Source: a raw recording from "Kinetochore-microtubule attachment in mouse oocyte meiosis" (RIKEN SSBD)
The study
The authors ask how the stability of kinetochore-microtubule attachments is regulated in space and time during meiosis I in mouse oocytes, and examine Aurora B/C kinases and the phosphatase PP2A.

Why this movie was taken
It is one of a set of recordings of oocytes expressing different PP2A regulatory subunits (PR72, B55 and B56), probably to compare where they localise. Here the subunit is PR72 ("B2alpha" in the file name) fused to three mEGFPs. No drug or other treatment is recorded. Left panel: fluorescence, green for the PR72 fusion and magenta for H2B-mCherry (chromosomes), as a maximum projection of 17 planes 1.5 µm apart, so depth is lost. Right panel: transmitted light, middle plane only. Each panel is 30 µm wide. 60 frames, about 15 min apart, 0 to 887 min; the meiotic stage at time 0 is not recorded. Six frames are missing and black. Whole-field jumps are probably microscope re-centring. Images are smoothed, gamma 0.8, with fixed contrast per channel for this movie alone, so weak green may be mostly background; bleaching is uncorrected.

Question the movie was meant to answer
Where is the PR72 fusion relative to the chromosomes, and does its distribution change over time?

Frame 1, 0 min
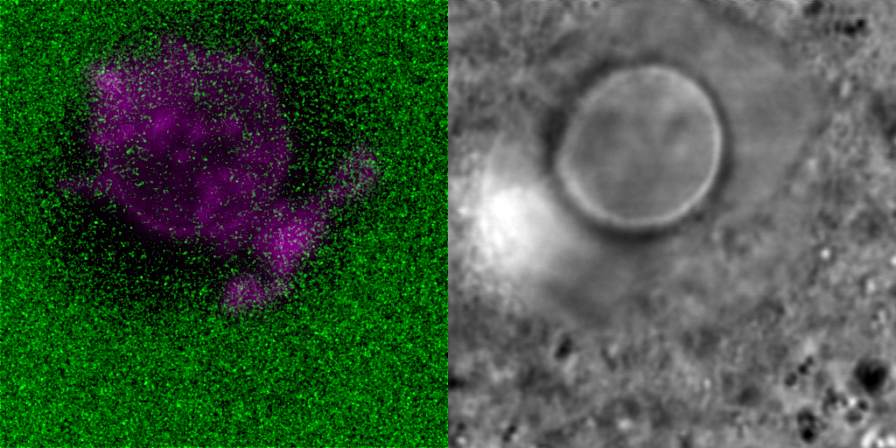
This is a fully grown mouse oocyte, apparently still in prophase I arrest, with its nucleus (the germinal vesicle) intact. Transmitted light shows a smooth nuclear region set in granular cytoplasm and containing a large, round nucleolus about 11 µm across. H2B-mCherry marks chromatin wrapped around this nucleolus as a shell with denser patches, and further clumps extend from it into the nucleoplasm. That resembles the "surrounded nucleolus" arrangement, which in other work is typical of oocytes competent to resume meiosis.

On resumption, the nuclear envelope breaks down, bivalents condense, and a spindle assembles without centrosomes. Kinetochores then attach to microtubules, and Aurora B/C phosphorylation destabilises those attachments. PP2A can oppose it, but its regulatory subunit largely determines where it acts. B56 is known to bring PP2A to kinetochores and centromeres; this recording asks whether PR72 also gathers near chromosomes or stays elsewhere.

For now, PR72-mEGFP signal is diffuse and grainy across the cytoplasm and weaker in the nucleus, most clearly around the chromatin, with no enrichment on it. The fusion is probably largely excluded from the nucleus, although a signal this weak may include much background. Envelope breakdown would remove that barrier and give PR72 access to the chromosomes.

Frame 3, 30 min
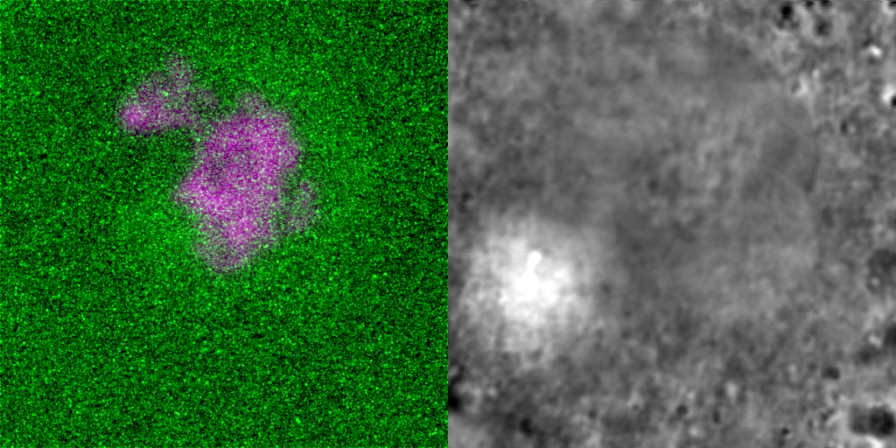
The oocyte has resumed meiosis: its germinal vesicle broke down between 15 and 30 min. At 15 min the nucleolus was still sharply outlined and PR72 still largely excluded; by 30 min the nucleolus has disappeared, leaving a smooth, organelle-poor area. In other work, rising Cdk1-cyclin B activity drives this switch by phosphorylating lamins, nuclear pore proteins and nucleolar components, and that is probably what happened here.

Without the nucleolus to wrap around, the chromatin has gathered into a brighter, irregular mass about 8 by 12 µm, with a smaller clump nearby. Condensation probably contributes, but individual bivalents are not resolved.

PR72-mEGFP now fills the former nuclear space, supporting the earlier reading that the envelope had kept it out. It is slightly stronger in the zone flanking the chromatin, without clear concentration on it. This may simply reflect more accessible volume where few organelles lie, or weak association with early microtubules, which are unlabelled here.

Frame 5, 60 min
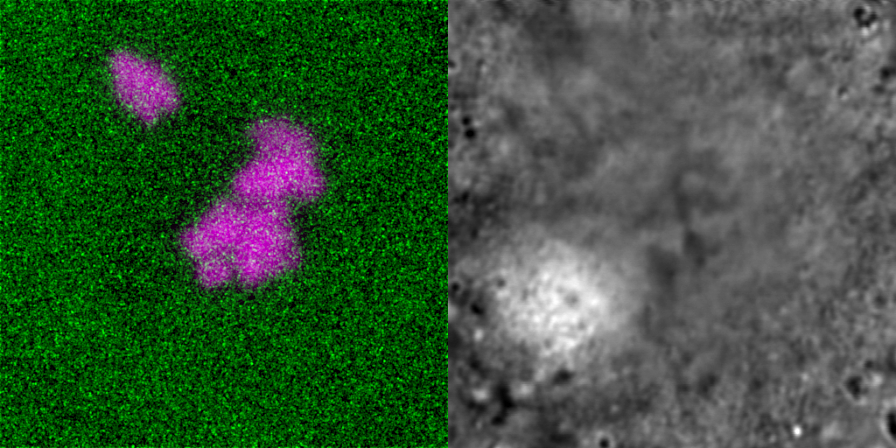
The oocyte is in early prometaphase I and is compacting its chromosomes. The loose chromatin fringes seen at 30 min have been drawn in, and H2B-mCherry is brighter and sharper-edged, as expected if condensin-driven condensation packs more histone into less volume. The main mass is now two joined lobes, probably groups of bivalents, though none is resolved. The smaller clump still reached toward it at 45 min; by 60 min it has become a compact body about 5 µm long, some 4 µm away. Shortening of the chromatin between them could explain this, as could early microtubule forces, which are unlabelled here.

The zone of stronger PR72-mEGFP flanking the chromatin had gone by 45 min and the pattern has reversed: on the chromatin and in the gaps beside it the fusion is now about a fifth weaker than in the surrounding cytoplasm, although the organelle-poor area persists. This weakens both earlier explanations, accessible volume and binding to growing microtubules, and suggests a transient around envelope breakdown. The signal is also dimmer overall, perhaps partly bleaching, and forms no kinetochore-like foci on the chromatin.

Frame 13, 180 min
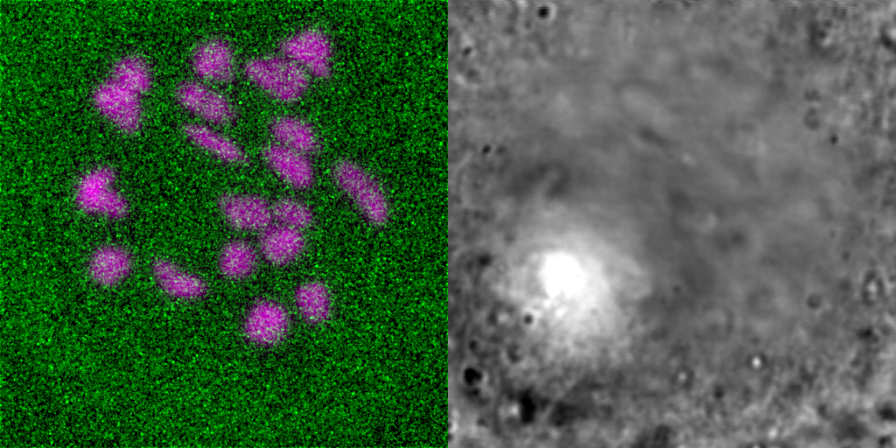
The oocyte is in prometaphase I, individualising its bivalents and spreading them through the former nuclear region. The main mass opened into a knobbly chain by 75 min and broke up progressively; by 105 to 120 min the smaller clump had resolved into two bodies, so it probably held about two bivalents. Now some 18 or 19 bodies are distinguishable, close to the 20 bivalents of a mouse oocyte, across about 21 µm.

Condensation alone would not push them apart. In other work, a growing ball of microtubules carries bivalents to its surface, then into a belt around the forming spindle. The hollow ring at 165 min fits either stage, but projection cannot separate them. Several rod-shaped bivalents now tilt the same way, perhaps reflecting an emerging spindle axis. They are not aligned on a plate.

PR72-mEGFP remains diffuse, somewhat weaker among the chromosomes than in surrounding cytoplasm, and forms no kinetochore-like foci even on isolated bivalents, where they should be easier to see.

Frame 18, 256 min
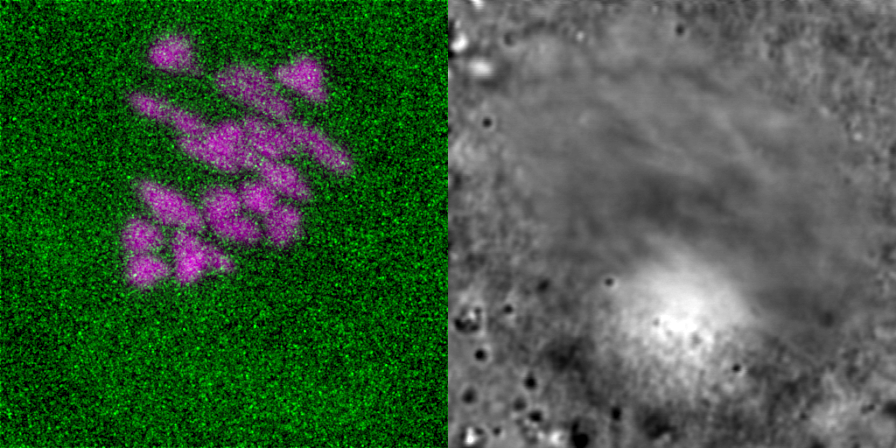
The oocyte is organising its bivalents along what looks like a bipolar spindle axis, the central task of prometaphase I. Most of the scattered bivalents gathered into an oblique, uneven band between 195 and 210 min, with only modest tightening since. Many are rod-shaped and lie parallel, roughly across the band, while faint streaks in transmitted light run the same way, probably spindle fibres. This strengthens the earlier guess of an emerging axis.

Poleward pull on homologous kinetochores would align bivalents like this, but polarity and attachments are unlabelled. In other mouse oocytes, many attachments are still being corrected at this stage, with Aurora B/C destabilising faulty ones. The band is too ragged for a metaphase plate: one bivalent sat well apart at 226 and 241 min, then lay closer by 256 min.

PR72-mEGFP stays diffuse and somewhat weaker around the chromosomes than in surrounding cytoplasm, with no kinetochore foci or visible spindle enrichment as alignment proceeds.

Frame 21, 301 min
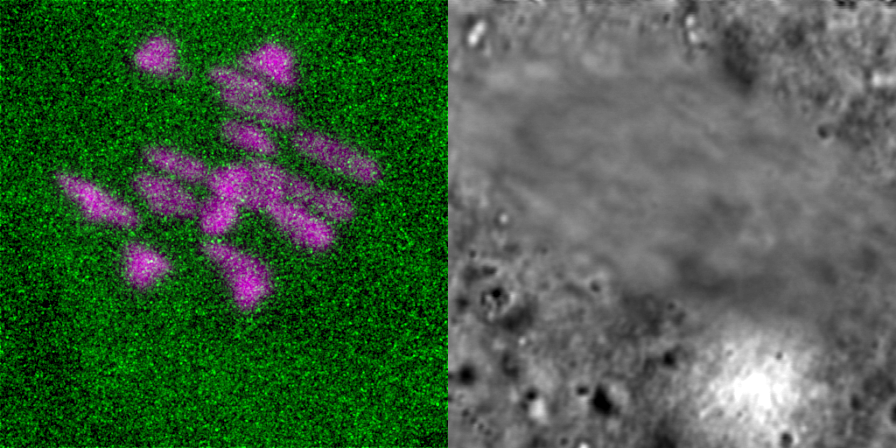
The oocyte is still in prometaphase I, and its bivalents are spreading along the presumed spindle axis rather than tightening into a plate. Their centres span about 12 µm along that axis at 256 min and about 15 µm by 301 min, widening steadily. One rod-shaped bivalent, about 6 µm long, moved outward on one side and now lies alone, its long axis still parallel to its neighbours.

The smooth, faintly streaked zone has also extended along this axis, though it is seen in one plane, so the spindle is probably lengthening. In other mouse oocytes, early kinetochore attachments are unstable and repeatedly corrected, so unbalanced pulling could displace bivalents from the equator. Persistent alignment suggests that many homologous kinetochores are pulled in opposite directions, but rotation or drift of the spindle could contribute to the apparent spread.

PR72-mEGFP remains diffuse, with no foci at the ends of even the isolated bivalent, so no visible kinetochore recruitment accompanies this rearrangement.

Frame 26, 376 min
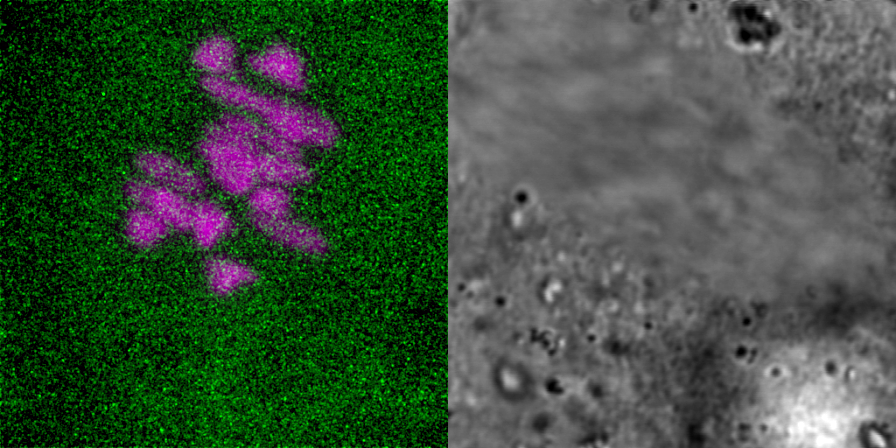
The oocyte has reversed the spreading seen at 301 min and is congressing its bivalents toward the spindle equator. Their centres span about 15 µm along the presumed spindle axis through 316 min, about 12 µm by 346 to 361 min, and about 10 µm now. The outlying round bivalent rejoined the group by 346 min; the isolated rod drew in more slowly, closing in by 376 min.

Many rods stay elongated parallel to the faint streaks in the organelle-poor zone, consistent with opposing pull on homologous kinetochores. In other mouse oocytes, attachments gradually stabilise as Aurora B/C phosphorylation at kinetochores is opposed by PP2A-B56, so more balanced forces probably drive this return, although changes in spindle shape or tilt could contribute. The band remains too ragged for a metaphase plate, and no homologues have clearly separated.

PR72-mEGFP is dimmer, perhaps from bleaching, but still diffuse, with no kinetochore foci. Congression therefore proceeds without visible PR72 recruitment to chromosomes.

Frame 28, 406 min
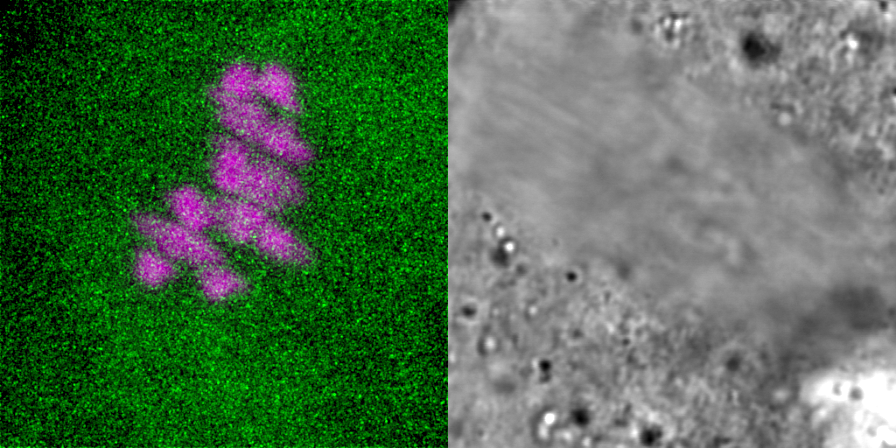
The oocyte continues congressing its bivalents and now appears to be in late prometaphase I. Their centres span about 8 µm along the presumed spindle axis, down from about 10 µm. Two rounded bodies at one end of the band had moved side by side by 391 min, and the middle bivalents then stacked more tightly by 406 min. One flank still sits off the line, so this is not yet a tight metaphase plate.

Most rods lie parallel to streaks in the organelle-poor zone, now clearer and tilted with them, so the spindle has probably rotated slightly. Opposing poleward pull on homologous kinetochores, helped by push on chromosome arms, could centre them this way. No homologues have separated, so cohesion presumably still resists that pull.

PR72-mEGFP remains diffuse. It is slightly weaker on the bivalents themselves, but the zone just around them is no weaker than the rest of the cytoplasm, so the spindle region does not exclude it. Its cytoplasmic signal is slightly stronger than at 376 min, so bleaching alone cannot explain that earlier dimness. The few bright specks on bivalents at 391 min are noise-like and did not persist as paired kinetochore foci.

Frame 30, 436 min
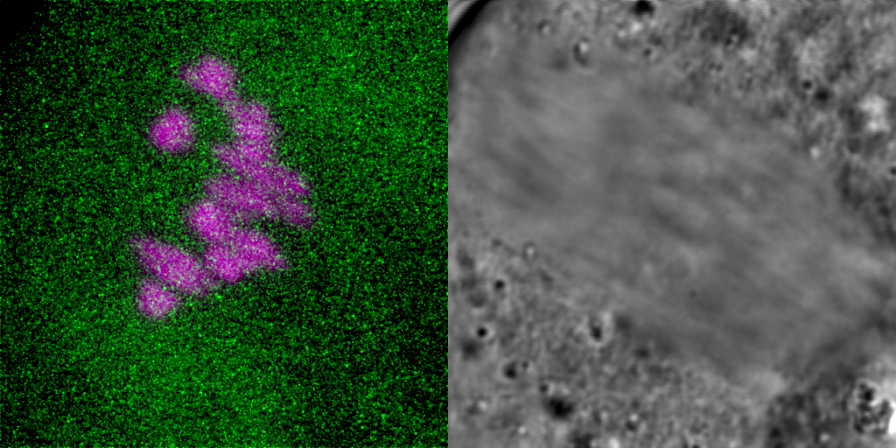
The oocyte's alignment is still unstable, because one bivalent has moved out of the equatorial band while most others stay clustered. A round body, seen roughly end-on, was at the band's edge at 421 min. By 436 min it lies clearly apart, about 2 µm further toward the pole nearer the oocyte surface, along the axis of the streaks. Unequal pulling on its two kinetochores, perhaps after loss or correction of an attachment on one side, could explain this, though attachments are unlabelled. It is probably a whole bivalent rather than a separated homologue, as no partner moves the opposite way.

Several rods reached well toward the other pole at 421 min, then became shorter or more overlapped in projection, suggesting fluctuating tension. The streaked spindle zone remains elongated. The oocyte edge is slightly nearer the chromosomes, possibly early spindle migration, but drift could also do this.

PR72-mEGFP remains diffuse, with almost no difference between the chromosomes, the zone around them and nearby cytoplasm; its main gradient is the fall toward the oocyte edge. No paired foci appear, even on the isolated bivalent.

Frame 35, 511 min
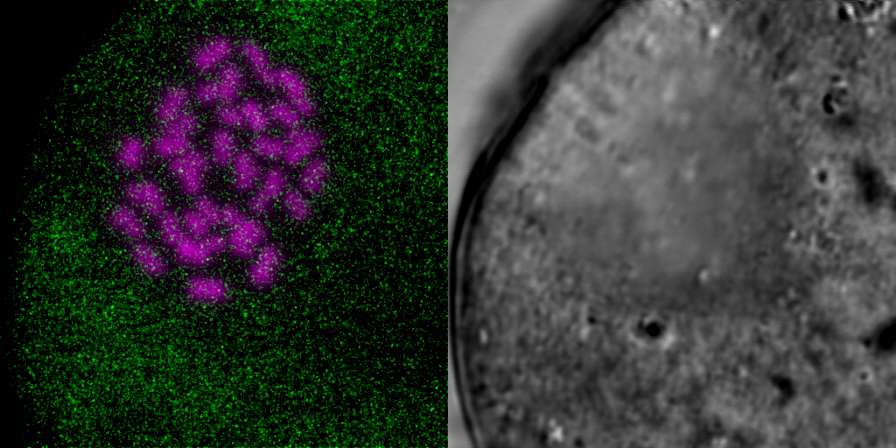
The oocyte has most likely entered anaphase I between 496 and 511 min, about 8 h after envelope breakdown. From 451 to 481 min the spindle, or the whole oocyte, turned until its axis pointed toward the viewer: parallel streaks faded and the rods became rounded bodies. At 481 and 496 min all 20 bivalents can be counted end-on, spread across the plate with paler gaps between them. By 511 min there are more than 30 smaller, dimmer bodies, many elongated and overlapping, and the bivalents' outlines have left the transmitted-light plane. Two homologue sets moving above and below that plane would explain this; tilt or refocusing alone fits less well. Separase cleavage of arm cohesin is the known trigger.

The bivalent seen "leaving" the band at 436 min joined the plate's rim, so early tilting probably explains that better than a lost attachment.

PR72-mEGFP remains diffuse, but in this end-on view it is clearly weaker across the whole chromosome group, in the gaps as well as on the chromosomes, than in the cytoplasm around it. Looking down the spindle stacks more spindle volume along the line of sight, so this suggests the spindle holds somewhat less of the fusion. No kinetochore foci appear even on these well-separated chromosomes.

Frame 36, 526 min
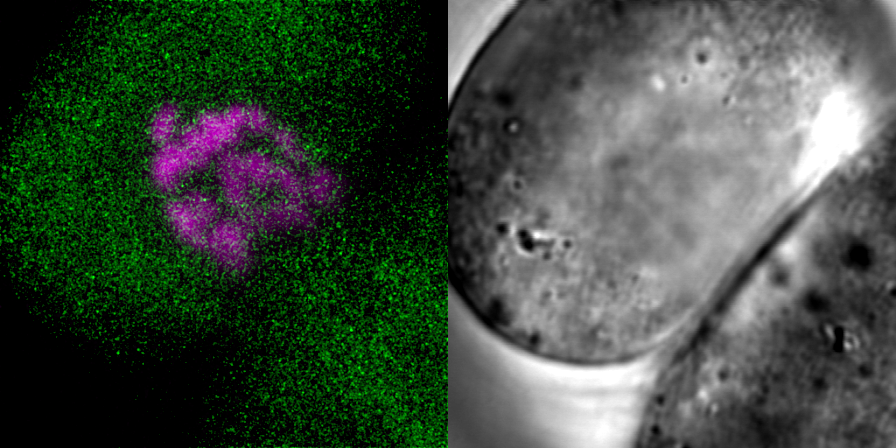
The oocyte is pinching off its first polar body, which strongly supports anaphase I onset between 496 and 511 min. A rounded protrusion, at least 24 µm across, now bulges from the larger cell, and a sharp boundary runs between them. Whether the last cytoplasmic bridge is cut cannot be judged from one plane. In other mouse oocytes, chromatin near the cortex organises an actomyosin ring, and falling Cdk1 activity with central-spindle signals lets it contract.

The separate bodies seen at 511 min have merged into a lobed, ring-like mass about 12 µm across, as expected when segregated chromosomes cluster. It overlies the protrusion's organelle-poor zone, so it is probably mainly the set destined for the polar body. The oocyte's set may lie outside the imaged volume or overlap in projection, so equal segregation cannot be checked.

PR72-mEGFP is diffuse in both protrusion and oocyte, indicating that both inherit it, with no clear enrichment at the furrow or on chromosomes.

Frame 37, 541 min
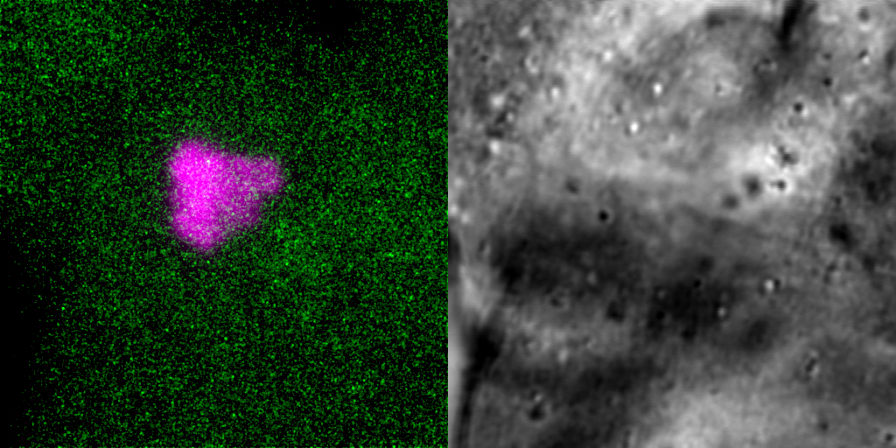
The segregated chromosomes have most likely clustered tightly in late anaphase or telophase I. H2B-mCherry now marks one dense, roughly triangular mass about 8 µm across, brighter and with fewer gaps than the lobed ring of about 12 µm at 526 min. As anaphase A ends, chromosomes crowd toward a pole and pack side by side, which would produce this; in other mouse oocytes they stay condensed and go into meiosis II without rebuilding a nucleus.

The field jumped, and the polar body's clear outline and boundary are no longer in view, though notches remain at two edges. This mass may therefore be the oocyte's set, the polar body's, or both overlapping along the viewing axis, so polar body release cannot be followed here.

PR72-mEGFP remains diffuse and does not collect on chromatin. A slightly stronger patch lies beside the mass; it could be spindle remnant or midbody, but also uneven cytoplasm, and needs to persist to count.

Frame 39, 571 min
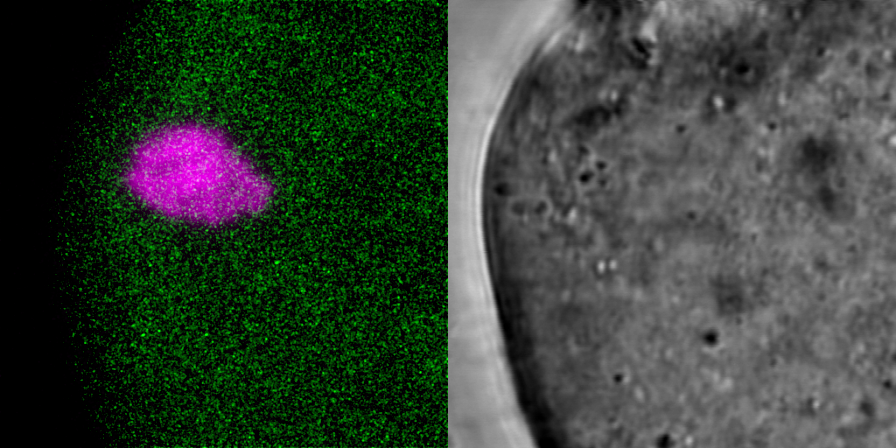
The segregated chromosomes remain packed in one clump about an hour after anaphase onset, as expected between meiosis I and II. The triangular outline at 541 min has become a smoother oval, about 10 by 7 µm, with a dimmer lobe at one end. Rounding may reflect tighter packing as spindle pull relaxes, but a changed viewing angle could do the same. Nothing resembles a re-formed nucleus, and no meiosis II plate has appeared.

The clump now lies about 6 µm, in projection, inside a smoothly curved cell surface. In other mouse oocytes the retained set stays beneath the cortex, where the second spindle forms. However, the field has moved again and no clear polar body boundary is visible, so this could still be either set or both overlapping.

PR72-mEGFP is diffuse up to the cell edge and nearly absent outside it, so the signal is cell-derived, although autofluorescence may contribute. The stronger patch beside the chromatin at 541 min did not persist, so it gives no support for midbody or spindle-remnant recruitment.

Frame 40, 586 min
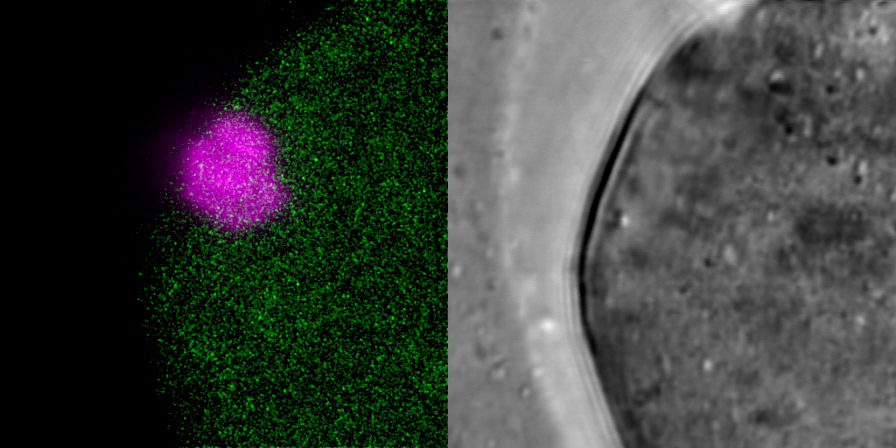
The chromosomes now lie just beneath the cell surface, with their near margin about 2 µm inside the membrane compared with about 6 µm at 571 min. In other mouse oocytes, the retained set is held against the cortex by Arp2/3-driven actin flow, while its chromatin maintains a cortical actin cap. That could be happening here, but the cell has also shifted in the field, so rotation or refocusing could bring the clump closer in projection.

The clump's dimmer lobe is gone, leaving a compact mass about 7 by 8 µm with a small notch. Further packing or an end-on view would both fit; no meiosis II plate is evident. Faint H2B-mCherry haze now extends beyond the cell edge, perhaps out-of-focus light from the polar body set. This modestly favours the main clump being the oocyte's own, but no polar body outline confirms it.

PR72-mEGFP stays diffuse in the cytoplasm and thins out around the cortical side of the chromatin, with no enrichment on it or in the overlying cortex.

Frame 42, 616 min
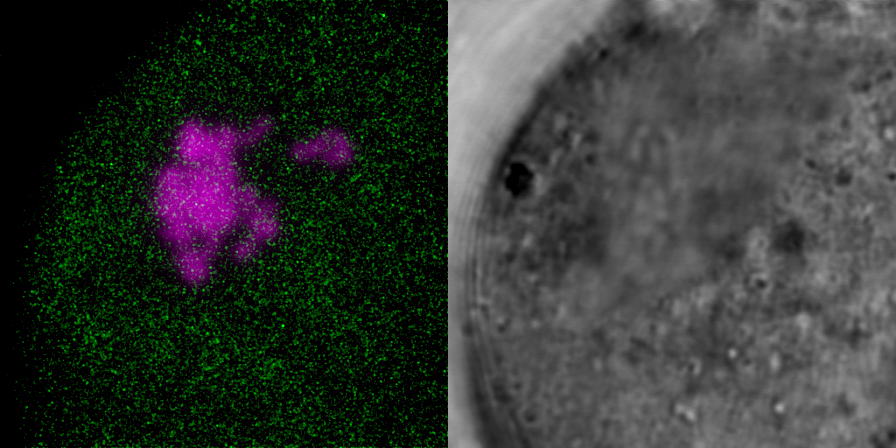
The retained chromosomes are probably entering prometaphase II, reopening the packed clump as a second spindle forms. A single lobe pushed out on the side away from the cortex by 601 min. By 616 min the mass had loosened abruptly into a lobed body about 11 µm long, with a partly detached cluster and a separate piece about 4 µm long, perhaps a few sister-chromatid pairs. Cdk1 reactivation and renewed microtubule forces would explain this about 105 min after anaphase onset, but neither is labelled. A smooth, organelle-poor zone extends from the mass past the separate piece, as expected for a spindle region. A changed viewing angle, or polar body chromatin contributing to the projection, remains possible.

The mass now lies about 7 µm inside the visible cell edge, so its closeness to the edge at 586 min was probably at least partly due to viewing angle and is weak evidence for cortical anchoring.

PR72-mEGFP stays diffuse, slightly weaker around the chromosomes, without foci on the newly exposed pieces.

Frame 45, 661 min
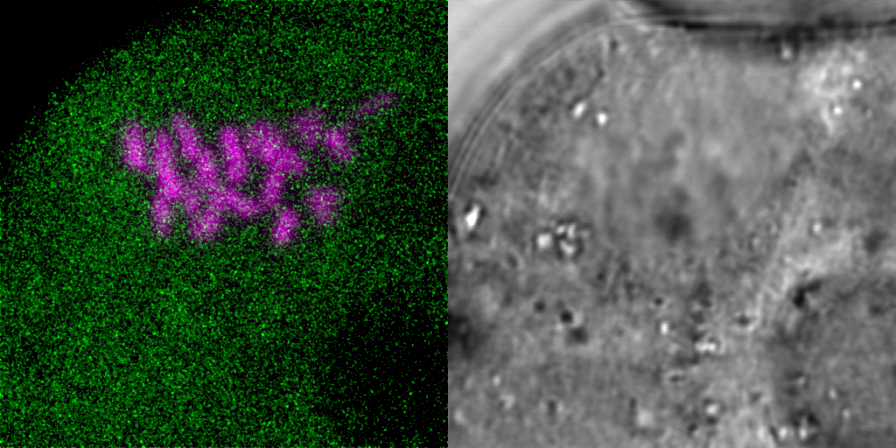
The oocyte is now individualising its chromosomes in prometaphase II, which strengthens the reading at 616 min and makes a viewing-angle change less likely. Clumps and single bodies had come away from the packed mass by 631 min, and by 661 min it had resolved into some 16 to 18 rods and rounded bodies across about 16 µm. The expected count is 20 sister-chromatid pairs, so overlap may hide a few. Many rods lie roughly parallel, across a loose band within the organelle-poor zone, suggesting that microtubule forces are already sorting them along a forming spindle. They have not reached a plate. A sharp boundary about 6 µm away could be the interface with the polar body, but this is not certain.

PR72-mEGFP is brighter throughout the cytoplasm than at 631 min. Such a broad jump could come from changed depth or position, so it need not mean more protein. It is slightly weaker on the chromosomes themselves, but between and just around them it matches cytoplasm at the same distance from the cell edge, so the deficit seen at 616 min is no longer evident. Still no paired kinetochore foci appear on isolated chromosomes.

